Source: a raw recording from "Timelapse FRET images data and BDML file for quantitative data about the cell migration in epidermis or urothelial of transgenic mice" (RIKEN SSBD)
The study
The authors use intravital two-photon imaging to compare cell movement in ear epidermis and bladder urothelium of anaesthetised adult mice expressing the ERK FRET sensor EKAREV. Across the collection, tissue is unwounded, needle-wounded (skin) or laser-ablated (bladder); some wounded mice received the MEK inhibitor PD0325901.

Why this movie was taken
It is one of several unwounded bladder recordings, with no wound or drug recorded. It films the boundary between urothelium and lamina propria; the latter holds capillaries and interstitial cells. The sensor is nuclear (EKAREV-NLS), so grey marks nuclei. Only the FRET (YFP) channel is shown, as an 8-bit rendering; it is not a ratio, so brightness does not report ERK activity. Excitation 840 nm; 0.552 µm/pixel, 512 x 512 pixels (about 283 µm across). 80 frames, 3 min apart, 0 to 237 min. Frames 4, 34, 44, 60 and 66 are black (missing time points). Each frame is one optical plane, apparently chosen from a z-stack; focus varies, so the layer in view and brightness can change for optical reasons. Frames are not aligned: whole-field jumps can be animal or stage motion. Lightly smoothed, fixed contrast, gamma 0.7.

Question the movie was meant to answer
Do cells at this boundary in unwounded bladder change position over about 4 h, and if so, which ones and how?

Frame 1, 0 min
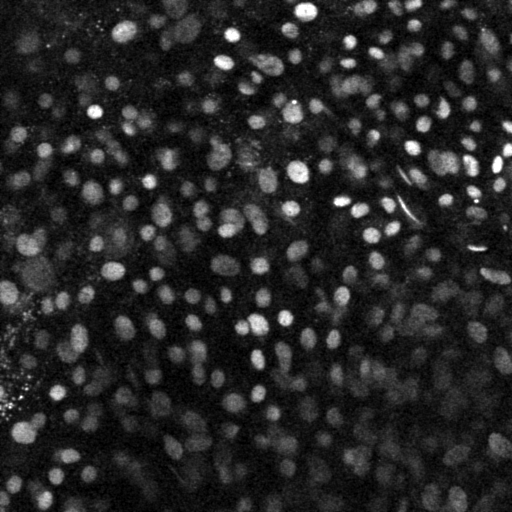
The bladder lining is a stratified epithelium on a vascular bed. Small basal cells sit on the basement membrane, with larger intermediate cells above them and very large, often polyploid umbrella cells facing the urine. The lamina propria beneath holds capillaries, fibroblasts and immune cells. In other work, adult urothelium turns over very slowly, so its cells would be expected to hold their places while the wall stretches and relaxes, whereas blood-borne or interstitial cells could travel. ERK activity helps drive epithelial migration after injury, and this unwounded tissue provides the baseline: which cells move without a wound, and does the sheet shift as a whole?

At the start the tissue looks intact, with no gap or cleared area. The plane cuts several layers obliquely: many compact, round nuclei about 8 µm across, probably basal cells, lie among oval nuclei of 12–16 µm, probably intermediate cells, and a few larger, faint ones that may be umbrella cells or simply out of focus. Sliver-thin nuclei up to about 18 µm long fit endothelial cells or fibroblasts seen edge-on, so stroma probably enters the plane there. Bright cytoplasmic-looking granules at one edge may be autofluorescent lysosomes. One frame cannot show which cells are motile.

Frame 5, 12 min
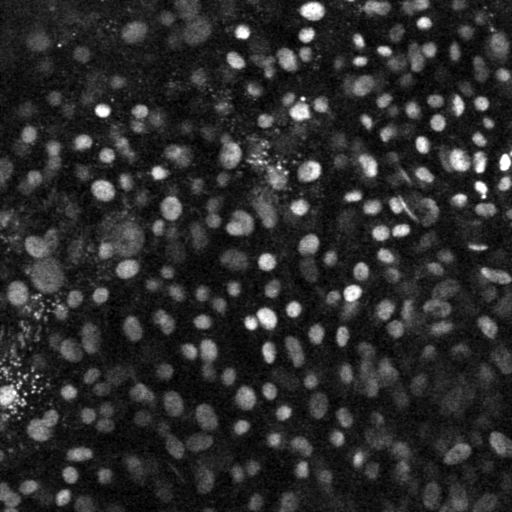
The epithelium is sliding as a connected sheet over tissue that stays put. Most round and medium nuclei have moved about 4–6 µm from the granule-rich side toward the region with slivers, keeping their neighbours. The sliver nuclei and several large ovals barely moved, and one compact nucleus has drifted up against a sliver. Whole-animal or stage motion would carry both groups together, so this is real shear between layers, roughly 0.3–0.5 µm/min.

The stationary cells are probably lamina propria fibroblasts or endothelium, so some ovals I called intermediate cells are more likely stromal. Shared direction and kept neighbours fit either passive shear, as the bladder fills or relaxes its wall, or collective crawling on the basement membrane; nuclei alone cannot separate these. A steady drift without backtracking would be compatible with both.

The ring-like nucleus beside the sliver and the granular cells sharpening elsewhere probably reflect a changing focal depth, not new arrivals. No cell is clearly migrating alone.

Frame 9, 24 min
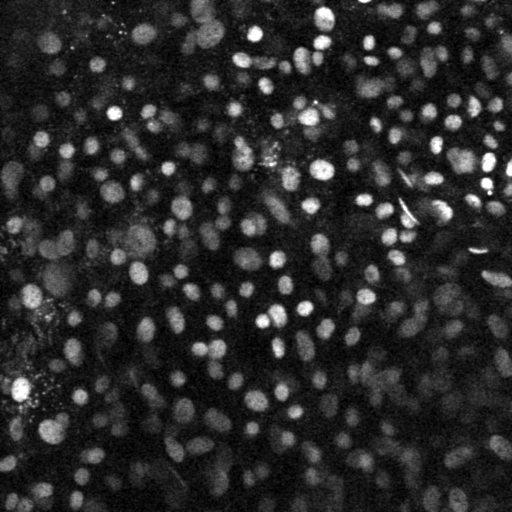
The whole thickness of epithelium keeps sliding over the stroma. Compact nuclei, medium ovals and most of the largest, probably superficial, nuclei advance together by about 6–7 µm, without backtracking and at roughly 0.5 µm/min. The slivers and some ovals deeper in the stromal region barely shift. Slip therefore seems concentrated at or just below the epithelium–stroma boundary, not between epithelial layers. Granular cells travel with the sheet, so they are probably epithelial.

Near the longest sliver, the sheet deforms. The compact nucleus touching it moves about 10 µm, following the sliver's long axis and closing on a neighbour ahead (about 14 to 9 µm apart). The anchored stromal cell, or the matrix around it, may be deflecting this cell. Steady motion argues against rapid back-and-forth wall contractions but allows slow stretch or collective crawling. The brightening crescent nearby could be a nucleus entering the plane.

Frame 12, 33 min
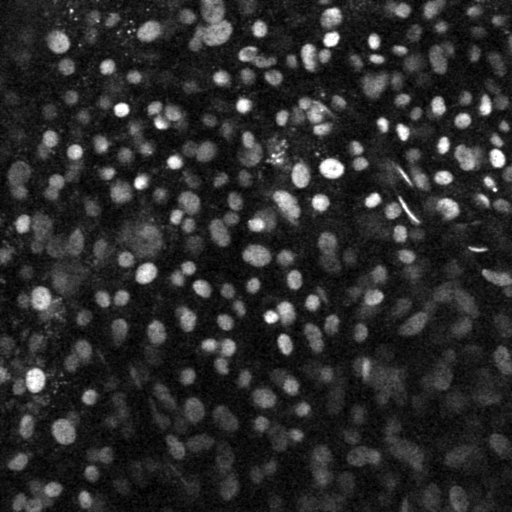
The epithelium keeps sliding over an anchored stroma, now unevenly in time and within the sheet. Most compact and oval nuclei advance about 4–6 µm in the same direction with neighbours retained, slowly in the first 3 min and then at roughly 0.6 µm/min, while the slivers and the elongated stromal nucleus beside them hold still. Slow stretch of the wall or collective crawling still fits.

The large bright nucleus among granules moves about 9–10 µm while smaller nuclei nearby move 5–6 µm, so some slip within the epithelium is likely, contrary to my earlier note.

The two compact nuclei by the long sliver disappear without reappearing ahead; probably they left the plane, so their deflection cannot be followed. The crescent has filled into a rounder nucleus, supporting its entry into the plane. Fading large nuclei and an emerging arc of elongated stromal nuclei, perhaps around a capillary, suggest a deeper focus rather than recruitment.

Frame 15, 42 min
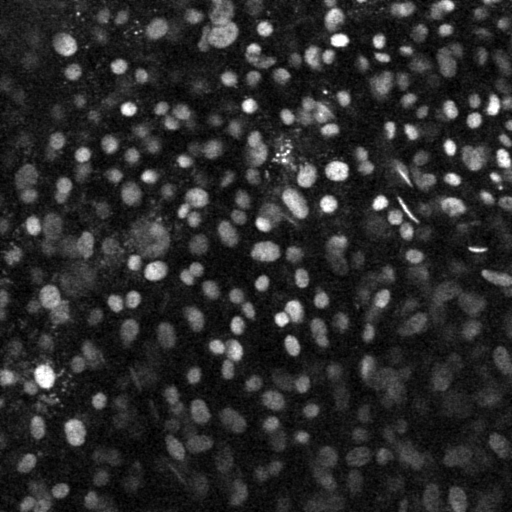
The epithelium keeps sliding over an anchored stroma without pausing or reversing. Most nuclei advance another 3–6 µm with their neighbours, and a few near the slivers move about 7 µm. The slivers and the elongated stromal nuclei stay within about 1 µm. Faint spindle-shaped nuclei far from the main slivers also hold still while round nuclei pass them, so the anchored layer probably extends widely beneath the sheet.

The large bright nucleus among granules now moves 5–6 µm, matching its neighbours. The within-epithelium slip I inferred earlier was therefore not sustained, or partly reflected focus. Speed still differs between regions, which suggests the sheet deforms as it slides.

Another compact nucleus beside the long sliver moves about 4 µm, mostly along the sliver's axis, while the one behind follows the general drift. This supports local deflection around anchored tissue, though the nucleus may simply be passing at another depth. Slow wall stretch and collective crawling both remain possible; no cell clearly migrates alone.

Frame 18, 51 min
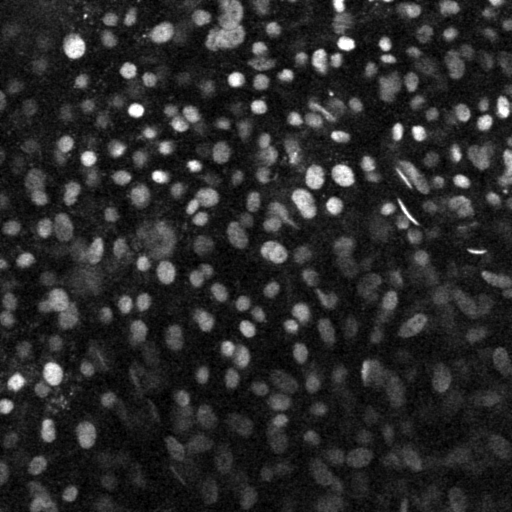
The epithelium goes on sliding steadily over an anchored stroma. Compact nuclei, medium ovals and the very large, diffuse nuclei advance about 4–6 µm in the same direction with neighbours mostly kept. The slivers and several elongated stromal nuclei stay within about 1–2 µm.

More of the anchored layer now comes into view beneath the sheet. Thin streaks sharpen among the round nuclei far from the first slivers and stay put. One looks like a tail on a compact nucleus, but the nucleus drifts about 3–4 µm along while the streak does not follow, so it is probably a stromal nucleus or process at another depth, not the trailing edge of a crawling cell. The granules next to the large bright nuclei travel with the sheet and fade, which fits a deeper focus here.

This widens the evidence for slip at the epithelium–stroma boundary. Steady, shared drift still fits slow stretch or collective crawling, and no cell clearly migrates alone.

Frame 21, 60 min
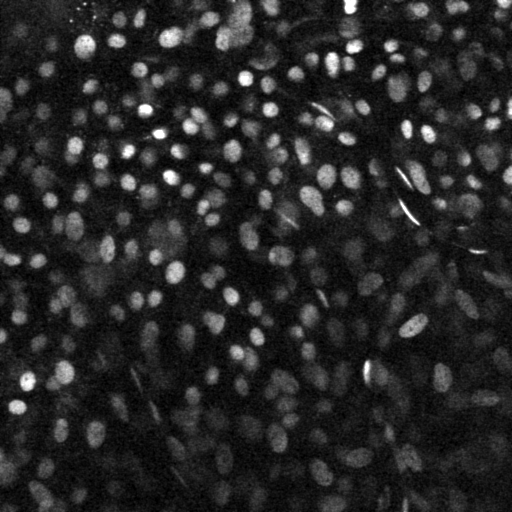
The epithelium keeps sliding over an anchored stroma, without pausing long or reversing. Compact, medium and very large diffuse nuclei advance about 4–6.5 µm (roughly 0.5–0.7 µm/min), mostly with the same neighbours, while the slivers and many oval nuclei deep in the stromal region stay within about 1–2 µm. Matching size but opposite behaviour confirms that ovals alone cannot be called intermediate cells; the still ones are probably fibroblasts or endothelium.

The nucleus that seemed to have a tail has now moved about 6–7 µm away, leaving a sharp, stationary sliver behind. That strengthens the reading of two cells at different depths rather than one crawling cell. Likewise, a bright crescent on another nucleus resolves into a fixed sliver beside a separate oval, largely through a change of focus toward the stroma.

More slivers and faint curved strands emerge, possibly capillary walls or fibroblasts. Passive stretch and collective crawling remain unresolved.

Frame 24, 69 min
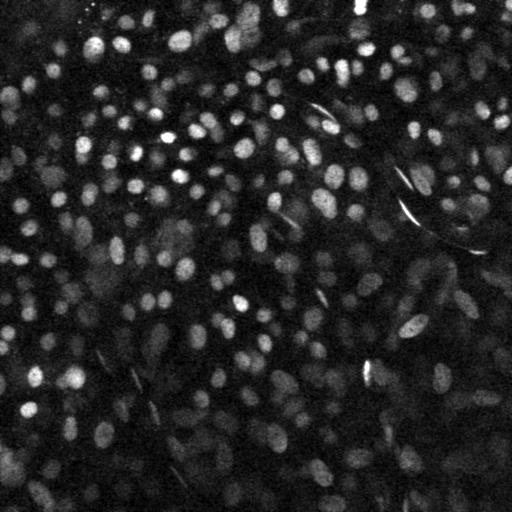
The epithelium keeps shearing over an anchored stroma without pausing or reversing, but its cells no longer all share one direction. Compact, medium and large diffuse nuclei advance about 4–7 µm (roughly 0.5–0.7 µm/min), while the slivers and the deeper ovals among them stay within about 1 µm.

Where the sheet passes the middle slivers, several compact and oval nuclei veer away from the main drift and move obliquely, roughly parallel to the slivers' long axes; nuclei further back keep to the original course. The anchored tissue may be aligned with the local strain or may guide the cells passing it. This extends the earlier single-cell deflection to a small group, still consistent with uneven stretch or collective crawling.

A thin strand now links the longest sliver to the next one, suggesting a continuous endothelial wall or fibroblast process. Because it sharpens in place and another stationary sliver appears elsewhere, changing focus is more likely than growth.

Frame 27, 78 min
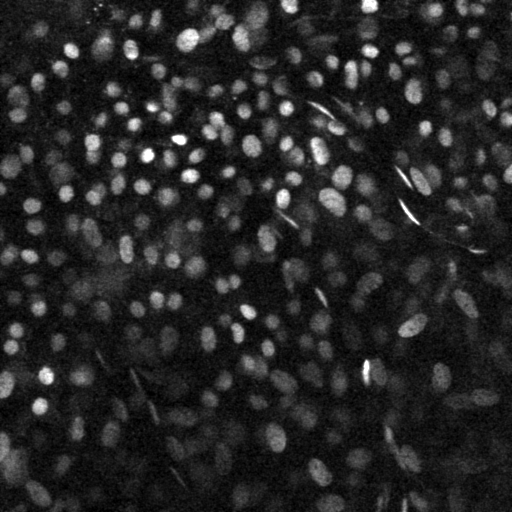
The epithelium keeps shearing over an anchored stroma, and its own cells are being moved unevenly. Compact nuclei on the trailing side advance about 5–7 µm, while a pair of overlapping nuclei and several ovals further ahead advance only 2–4 µm, so some gaps close by about 3 µm. The slip itself is steady, at 0.5–0.6 µm/min relative to the slivers. The whole tissue, slivers included, is nudged by about half a micrometre between frames, probably by breathing or stage motion, so a slower start followed by a faster finish in the raw motion is not a change in the sheet's pace.

Cells near the middle slivers still move obliquely, roughly along the slivers' axes, but a compact nucleus in the upper sheet veers about 4 µm to the opposite side. Directions therefore splay, which weakens guidance by the slivers as the sole explanation and suggests uneven local strain or crawling.

Beside another sliver, an apparently single broad nucleus separates into a fixed, narrow stromal nucleus and a fainter one that moves on, so these were two cells overlapping in projection, not a division. Neighbours are mostly kept, and no cell clearly migrates alone.

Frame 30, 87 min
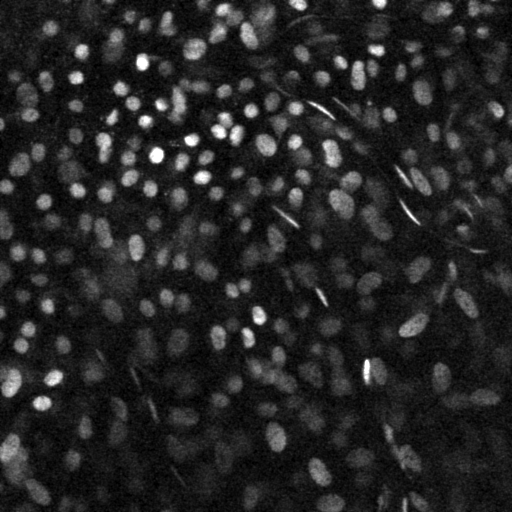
The epithelium keeps sliding over an anchored stroma at a nearly constant pace, but neighbouring cells now travel at different rates. Most nuclei advance about 4–7 µm relative to the fixed slivers, at 0.5–0.6 µm/min in every 3 min step. Much of the apparent slowing midway is shared by the slivers and so is tissue or stage motion. No reversal is seen, and so even a drift fits slow wall stretch or collective crawling but not intermittent contraction.

A tight trio of compact nuclei keeps its formation and advances about 5 µm, while the larger oval just ahead moves nearly 8 µm, opening a gap behind and closing one in front by about 3 µm each. If larger nuclei lie in the intermediate layer, this revives the within-epithelium slip I doubted at 42 min; uneven in-plane strain could also explain it.

On the trailing side, one bright compact nucleus shifts only about 2 µm and becomes more elongated, while its neighbour moves 4–5 µm. It may be held by tissue below, or rotating. No cell clearly migrates alone.

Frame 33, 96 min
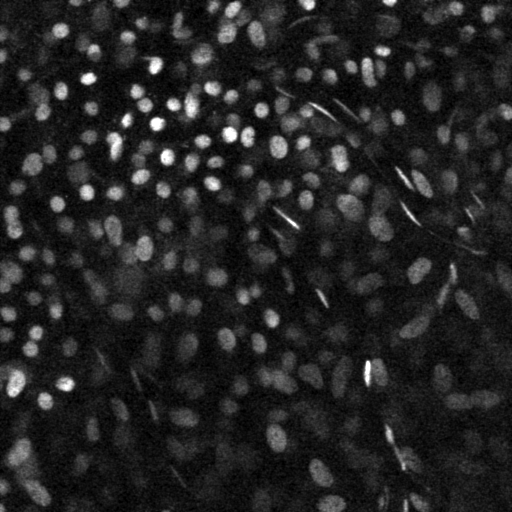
The epithelium keeps sliding over an anchored stroma at an even pace. Most nuclei advance about 5–7 µm without a pause or reversal, while the slivers and neighbouring stromal ovals move about 1 µm or less. A bright nucleus in the upper sheet slides about 7 µm past a faint strand that stays almost in place, so a strand that first projected ahead now trails behind. It is therefore probably a stromal process at another depth, not a crawling cell's protrusion.

The larger oval ahead of the compact trio again moves fastest, about 7 µm against 5 µm for the cell in front. This sustained difference strengthens within-sheet strain or slip between layers. One trio nucleus lags and fades, loosening the formation.

On the trailing side, a compact nucleus shifts under 2 µm and looks rounder while its neighbour moves about 7 µm; it may be tethered or at another depth. Slow stretch and collective crawling remain unresolved.

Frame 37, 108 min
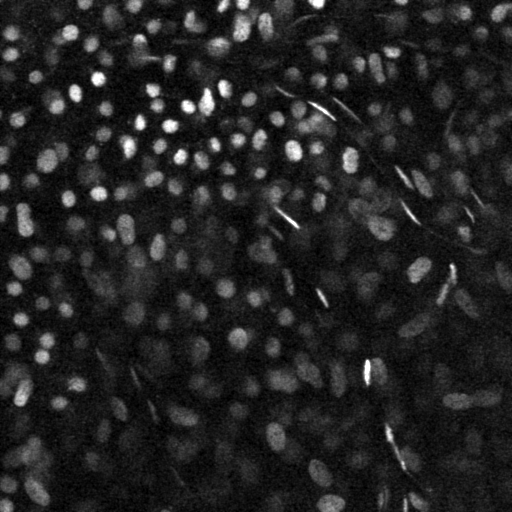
The epithelium keeps sliding over an anchored stroma without reversing, and part of it now turns as it goes. Most nuclei advance about 5–9 µm in 12 min (roughly 0.45–0.7 µm/min), while the slivers and several stromal ovals stay within about 1 µm. Nuclei approaching the middle slivers bend obliquely, by as much as 5 µm sideways, whereas most of those in the upper sheet stay closer to the original heading; only isolated nuclei veer to the opposite side. Rows that were neighbours therefore part. This strengthens the uneven-strain reading, though crawling cells deflected by anchored tissue could look similar.

Rearrangement stays local: one compact nucleus moves about 10 µm while the one behind moves 6–7 µm, widening their spacing from about 11 to 14–15 µm.

The nucleus that passed the faint strand moves another 8 µm and leaves it behind, again indicating two structures at different depths. One elongated nucleus becomes teardrop-shaped beside a fainter neighbour; it may be squeezed, or the two may overlap. No cell clearly migrates alone.

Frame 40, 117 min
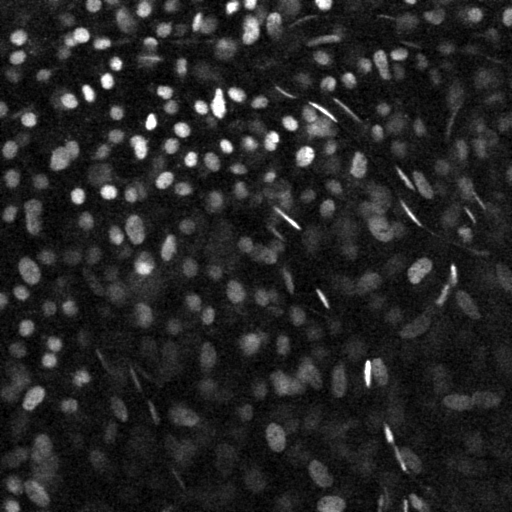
The epithelium keeps sliding over an anchored stroma, and its cells still deform as they pass it. Most nuclei advance about 4–7 µm in 9 min without reversing, while the slivers and stromal ovals keep their places. Near the end the whole tissue jerks forward and back by about 1.5 µm, slivers included. Measured against the slivers, the epithelium does not slow but moves at about 0.5–0.6 µm/min throughout. In the upper sheet, a compact nucleus travels 6 µm past a strand that stays put, again indicating separate depths.

Beside the long sliver, a compact nucleus moves about 9 µm obliquely, roughly along the sliver's axis. It closes from about 20 to 13 µm on a broad nucleus that moves only about 3 µm. The two may lie in different layers, or the sheet may be compressing locally; deflection near anchored tissue therefore recurs.

The teardrop-shaped nucleus keeps its point while moving 6–7 µm, favouring real elongation or two cells travelling together over chance overlap with fixed tissue. Another nucleus brightens on one side as it drifts, probably through focus or overlap, with no sign of division. Stretch and collective crawling remain unresolved.

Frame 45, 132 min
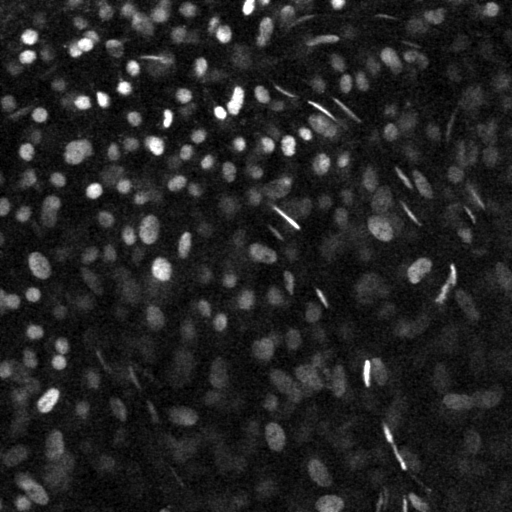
The epithelium keeps sliding over an anchored stroma without reversing. Most nuclei advance about 6–10 µm in 15 min at an even 0.5–0.6 µm/min relative to the slivers, while the slivers and well-resolved stromal ovals stay within about 1 µm.

Beside the long sliver, the compact nucleus moves another 10 µm obliquely and draws closer to the broad nucleus, which sharpens into an oval and shifts only about 2 µm. That oval is therefore probably stromal, so their approach at 117 min is better read as the sheet passing over an anchored cell than as compression within it.

Real stretching does appear further back: the compact nucleus ahead of the teardrop-shaped one moves about 14 µm against 10 µm, widening their spacing from about 11 to 15 µm. The teardrop loses its point, tilts and looks lobed, so two overlapping nuclei travelling together are now more likely, though one flexible nucleus remains possible.

Among the stromal ovals, a small bright granular body with a short tail appears at 126 min where nothing similar lay 3 min before, and a fine-textured one lies about 15 µm away at 132 min. If they are one cell, this is the first candidate for independent migration, perhaps an interstitial leukocyte.

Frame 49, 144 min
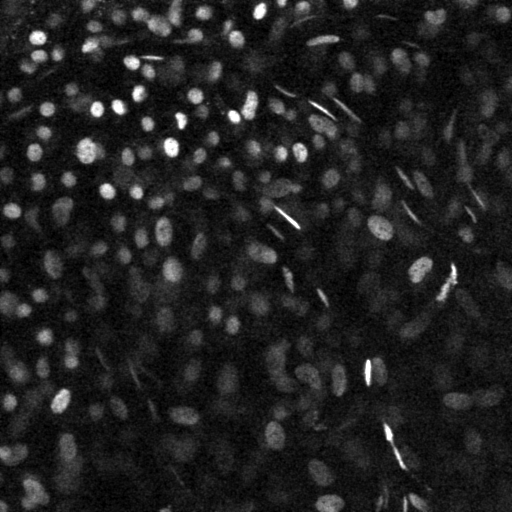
A cell among the deeper stromal ovals is now migrating on its own, while the epithelium keeps sliding past. Its ragged, fine-textured nucleus can be picked out in each frame from 135 min. It emerges beside a fixed oval, moves about 20 µm roughly across the sheet's drift by 141 min, stretching and spreading as it goes, then doubles back by about 7 µm. That is roughly 2–3 µm/min, at least four times the sheet's speed and in another direction, so neither drift nor stage motion carries it. A thin, deformable nucleus built of small clumps suggests a granulocyte, whose mouse nuclei are lobulated or ring-shaped [PMC1310526], but the nuclear signal alone cannot identify it.

The epithelium advances about 5–9 µm (0.4–0.7 µm/min) at an even pace without reversing, while the slivers and sharp stromal ovals stay within about 1 µm. Beside the long sliver, the broad oval holds still while a compact nucleus emerges at its leading end, supporting the 132 min reading that epithelium is passing over a stromal cell. Beyond the middle slivers, two compact nuclei close from about 9 to 7 µm, so local strain continues. The sheet itself could still be stretched or crawling.

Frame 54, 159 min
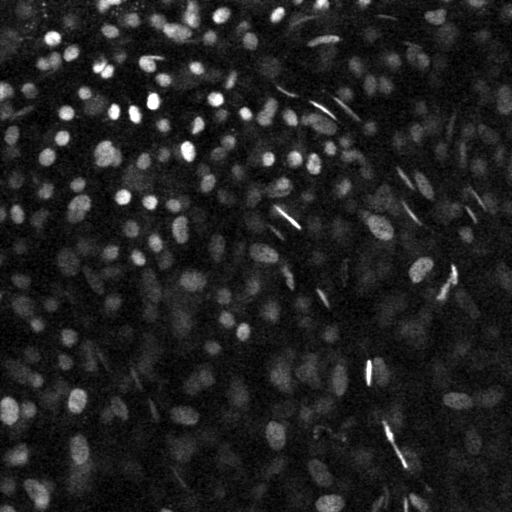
The migrating stromal cell keeps patrolling a small territory while the epithelium slides on. Its ragged nucleus turns back past the fixed oval, is partly hidden behind it at 150–153 min, then crosses nearly 20 µm in 3 min to reappear on the far side and stretches to about 17 µm long by 159 min. Steps of 8–19 µm per frame (about 3–6 µm/min), with repeated turns and reshaping, make a motile leukocyte the likeliest reading, probably a granulocyte. A second, fainter nucleus of the same texture appears beyond the middle slivers at 153 min and elongates, so more than one such cell is present.

Most compact and oval epithelial nuclei advance about 7–10 µm in 15 min without reversal, at a constant 0.5–0.6 µm/min relative to the slivers, which shift by about 1 µm or less. Beside the long sliver, a second compact nucleus now overlies the fixed oval, further evidence that the sheet passes over it.

The sheet still strains locally. In the upper sheet, one nucleus advances about 11–12 µm while the one ahead moves 6–7 µm and veers aside, closing their gap from about 24 to 18 µm. Nearby, a compact nucleus gains a touching partner that first looks dim and ragged, so it probably entered the plane; no mitotic figure is seen.

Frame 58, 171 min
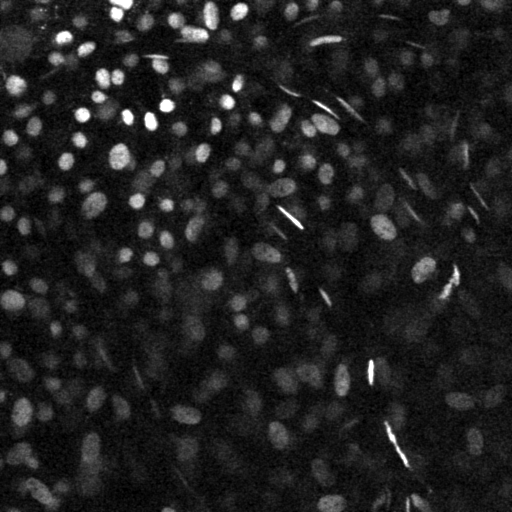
The epithelium keeps sliding over an anchored stroma without reversing. Most compact and oval nuclei advance about 5–9 µm at a steady 0.5–0.6 µm/min relative to the slivers, and the sliver-associated ovals stay fixed.

In the upper sheet, the touching pair of compact nuclei separates steadily, from about 5 to 8 µm between centres, while both ride the drift. Local stretch or different layer depths could explain this; very late daughter-cell separation is possible, but no mitotic figure was seen. Nearby, a nucleus that seemed joined to a strand slides beneath and past it, again indicating separate structures. A lobed nucleus becomes a smooth oval as its side lobe fades, so it was probably two overlapping nuclei.

Among the deeper stromal ovals, the ragged nucleus contracts from its stretched form into a compact, looped clump, moves about 15 µm in 9 min and then dims, probably leaving the plane. The faint streak nearby is a separate, fixed stromal strand that was there before the cell arrived. The second ragged nucleus near the slivers shifts about 15 µm and also changes shape before it is lost. Rapid lengthening and rounding of so thin a nucleus fits migrating granulocytes; their identity remains a guess.

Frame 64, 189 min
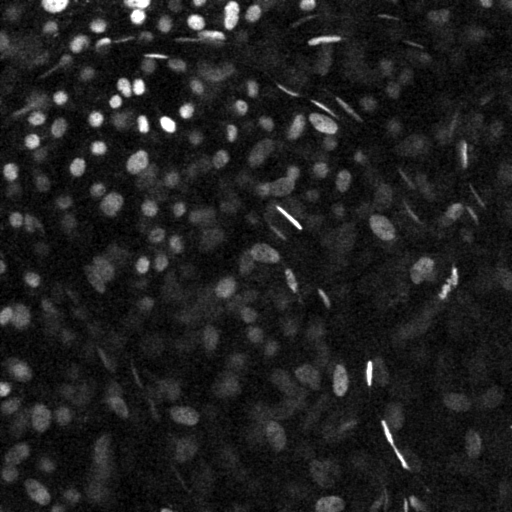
The epithelium keeps sliding over an anchored stroma. Most compact and medium nuclei advance about 8–13 µm in 18 min without reversing, and measured against the stationary slivers the pace is nearly constant at about 0.5–0.6 µm/min. So steady a drift is compatible with slow wall stretch or collective crawling. Its heading, though, has turned: much of the sheet now moves some 15–20° off its original course, toward the side of the middle slivers.

Local strain persists: on the trailing side, one compact nucleus moves about 11 µm while the cell ahead moves only about 6 µm, closing their spacing from 14 to 10 µm. An elongated bright nucleus in the upper sheet also tilts. The touching pair stops separating and stays about 8 µm apart, giving no added support for late daughter-cell separation. A strand that now looks like one nucleus's tail stayed in place while the nucleus slid along it, so the two are probably separate.

Among the deeper ovals, the brightest serrated nucleus holds within about 1 µm, as it has since it came into view, so it is probably an anchored stromal or vascular cell rather than a leukocyte. A small ragged nucleus does reappear near the lower slivers at 180–186 min, changing from a bar to a loose streak over several micrometres.

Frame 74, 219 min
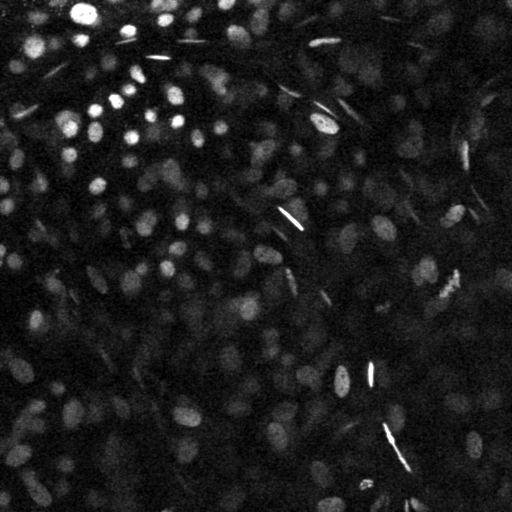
The epithelium keeps sliding over an anchored stroma without reversing. Most nuclei advance about 14–21 µm in 30 min, at a constant 0.5–0.6 µm/min relative to the fixed tissue. Around 201–207 min the whole tissue jerks forward and back by nearly 2 µm, slivers included, so the sheet only appears to hesitate. Slivers and sharp stromal ovals otherwise stay within about 1–2 µm. Adjacent compact nuclei can differ by 6–7 µm in travel, so strain within the sheet or slip between its layers persists.

In the upper sheet, a row of compact nuclei brightens near 198–204 min and then drifts on together, which suggests cells entering the plane rather than dividing. The touching pair closes again and overlaps, and one member dims. Different depths now explain it better than late daughter-cell separation.

In the stroma, a small ragged nucleus moves about 11 µm from 213 to 219 min and is visible in the frame between, so it is probably one motile leukocyte. Near the lower slivers, a bright nucleus of two or three lobes changes outline at almost every frame, fades at 207–210 min and returns, staying within about 7 µm. It looks like a granulocyte lingering in one place and moving in and out of the plane.

